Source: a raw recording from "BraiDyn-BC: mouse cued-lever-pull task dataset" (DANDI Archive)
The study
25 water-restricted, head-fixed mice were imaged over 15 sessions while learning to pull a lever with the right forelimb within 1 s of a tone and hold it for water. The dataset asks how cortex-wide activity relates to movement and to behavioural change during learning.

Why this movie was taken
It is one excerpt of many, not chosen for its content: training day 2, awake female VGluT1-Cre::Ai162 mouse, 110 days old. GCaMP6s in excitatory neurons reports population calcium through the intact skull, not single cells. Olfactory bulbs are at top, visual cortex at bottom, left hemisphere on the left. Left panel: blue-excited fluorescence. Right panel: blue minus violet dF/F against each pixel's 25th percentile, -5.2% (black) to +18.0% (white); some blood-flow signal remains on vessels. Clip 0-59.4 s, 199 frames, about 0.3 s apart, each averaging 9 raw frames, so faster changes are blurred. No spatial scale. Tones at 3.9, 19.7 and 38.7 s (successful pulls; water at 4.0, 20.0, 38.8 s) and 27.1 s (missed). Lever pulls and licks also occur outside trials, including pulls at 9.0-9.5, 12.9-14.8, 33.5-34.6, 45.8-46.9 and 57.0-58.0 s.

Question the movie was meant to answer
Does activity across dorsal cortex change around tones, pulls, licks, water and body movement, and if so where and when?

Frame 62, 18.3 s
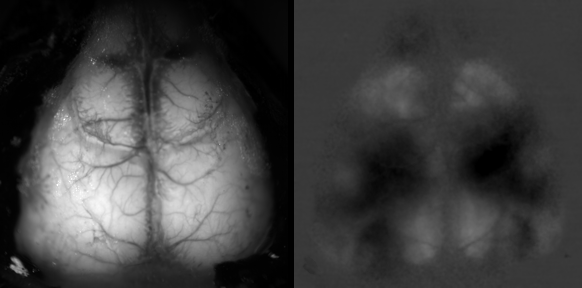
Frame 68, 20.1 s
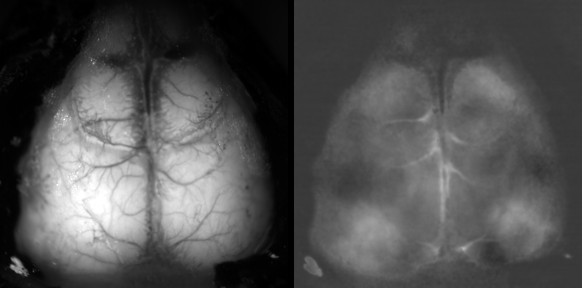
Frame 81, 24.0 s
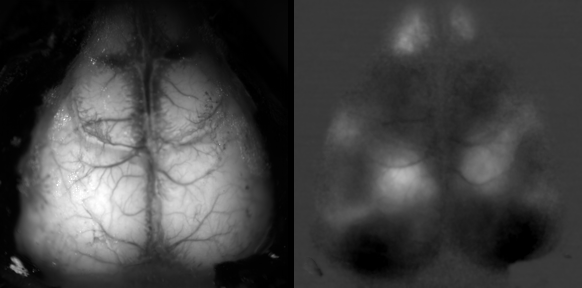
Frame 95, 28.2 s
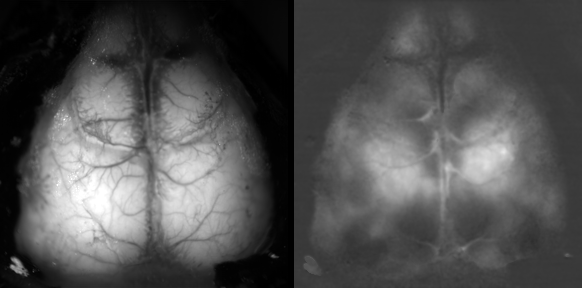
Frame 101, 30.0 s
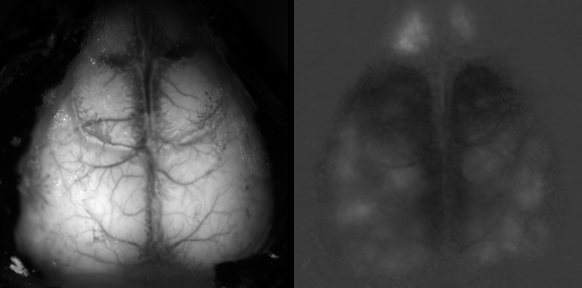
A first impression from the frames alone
Isolated visual bursts recur in quiet gaps shortly before self-timed movement. Seen: visual populations burst while central somatosensory cortex is near or below baseline (12.0, 17.7-18.0, 25.2-25.8, 33.0, 37.8, 45.0-45.6, 55.8 s). From the event times in the notes, six of these seven come about 0.5-1.2 s before the next pull or lick. The 17.7-18.0 s burst is the exception. Nothing in the background predicts visual recruitment in a tone-lever task. Inference: an eye movement, eyelid or pupil change, whisker or forepaw entering view, or an internal transition that precedes action. Quiet gaps here nearly always end in movement, so chance coincidence is a real alternative.

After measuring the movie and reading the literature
Visual cortex flares at rest; movement link unsettled
While this mouse sat still, the visual part of its cortex repeatedly lit up on its own; such flares also occur without any lever pull or lick at rest and in a non-responding mouse, and although this mouse's visual signal tended to be higher in the last second before it moved, two clips are too few to say the flares announce movement.

Two things could not be tested. Eye, pupil and face video were not available, so what triggers the bursts is unknown; and two one-minute task clips of this mouse are too few for a timing rule.

What is seen: in a mouse waiting in darkness to pull a lever, visual cortex lights up while central somatosensory cortex is at or near baseline. All 7 of 7 listed bursts are there, peaking at 6 to 15% dF/F against 0.03% background variation, in the blue signal as well (r = 0.97), with no drift. Medial posterior cortex often joins, weakly in three. One burst is nearly left only, three are right-heavy.

Do they herald movement? Six of 7 come 0.3 to 1.35 s before the next lever or lick event, but one of these precedes a tone-cued pull. In gaps of 3 to 5 s, 3.4 of 7 are expected by chance (p = 0.046). Four other windows give p = 0.08 to 0.38. Pooled over three task clips, burst timing shows no excess (p = 0.27 to 0.52).

Bursts do not need an upcoming pull or lick. In the same mouse at rest 8 of 10, and in a mouse that made neither 11 of 11, have none within 1.35 s, at rates broadly like the task clip. In 5 of 5 movies the load sensor shows no extra movement in the 2 s bin after bursts, a coarse test.

One result goes against the chance reading. The mean visual signal in the last 0.3 to 1.35 s before movement exceeds within-gap circular shifts in this mouse pooled over day 2 and day 15 (15 gaps, p = 0.004; p = 0.017 and 0.025 with more of the post-movement period dropped) and in three clips pooled (p = 0.024 to 0.036). The second task mouse alone shows nothing (p = 0.52 to 0.88). Recovery from a dip after the previous movement could contribute. p-values are uncorrected.

I therefore call the bursts confirmed and the movement link undecided. The best reading, an inference at about 60%, is ongoing visual activity of quiet wakefulness, perhaps partly linked to eye movements. Shimaoka and colleagues (PMC6510533) show strong ongoing activity in still mice, and V1 responds to saccades with retinas silenced. A lever-pull study finds visual cortex predicts pulls only close to the pull. The source paper plots visual cortex around pulls with a time course like pupil dilation; the passages read do not describe isolated quiet-gap bursts. What would be new is only the pre-movement link in somatosensory silence, which I put at 22%.

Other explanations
1. Genuine pre-movement rise in visual cortex in this mouse during the task (preparation, arousal, or eye, face or paw movement beginning before the lever): pooled same-mouse circular shift p = 0.004-0.025 for; isolated-burst timing on day 15 (p = 0.33-0.83), the other mouse (p = 0.52-0.88) and load sensor against. About 25%.
2. Recovery from a visual-cortex dip after the previous movement, making late gap higher than early gap: dips are seen near 16, 24 and 30.6 s; not separated from 1 in these clips. About 10%.
3. Light change at the eye, or paw/whiskers in view: task in darkness with infrared lights and carbon-filled gaps at the eyes; blue leak not excluded. About 3%.
4. Blood flow, image motion or display artefact: blue r = 0.97, drift 0.05 px. About 2%.
Eye movement is a possible trigger under the best reading and rival 1, not a separate share: published head-fixed saccade rate is 3.1 per minute, against 13-26 isolated bursts per quiet minute in five of six clips and 3.1 in the sixth, so saccades alone may be too few. Eye movements in these clips were not measured.

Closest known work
Nearest: PMC6510533 (opened). Same: widefield imaging of awake mice, strong ongoing activity over dorsal cortex while still and without eye movements, less bilateral in monocular V1. Differs: visual detection task with a wheel; no selection of moments when somatosensory cortex is silent and no timing to pulls. PMC9671502 (opened). Same: self-initiated lever pulls predicted from widefield calcium before movement, visual cortex included. Differs: decoding of regional signals; limb cortex most informative, visual cortex nearest the pull; no isolated bursts. PMC9534749 (opened): V1 units respond to saccades even with TTX in both eyes; differs in being single-unit recording, no lever. PMC10506534 (opened): saccade-responsive neurons across visual areas by two-photon. PMC12894671 (abstract only): spontaneous 5-Hz bouts in visual and retrosplenial cortex; 0.3 s frames here cannot resolve 5 Hz. Left as new: only the possible link of somatosensory-silent visual bursts to the next self-timed movement, which is unproven.

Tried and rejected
Noise, drift, blue-panel clipping and subtraction artefact: rejected. Gap-restricted null at three thresholds and five windows: significant only for the 0.3-1.35 s window. Without the tone-cued burst 5 of 6, p = 0.075. Circular shift with three exclusions: for this mouse pooled it stays below 0.05 and goes against a pure-chance reading; my first draft had not pooled it. Quiet-threshold check: rates at rest stay comparable except at the strictest threshold, 11.1 against 22.5 per min. Load sensor after bursts: no excess, 2 s bins only. p-values are uncorrected for the many tests. ROIs hand-placed per movie. Not runnable: eye, pupil and face alignment; full sessions.
Making of the movie: each frame averages 9 raw frames, so bursts are smeared and leads are uncertain by about 0.3 s; a short lead could include early movement response. The baseline is each pixel's 25th percentile within the clip, so 'below baseline' and the 2% quiet cut are clip-relative. The 1-min excerpt gives few gaps and cuts off the 59.1 s event. None of these would create the bursts, which are in the blue signal.

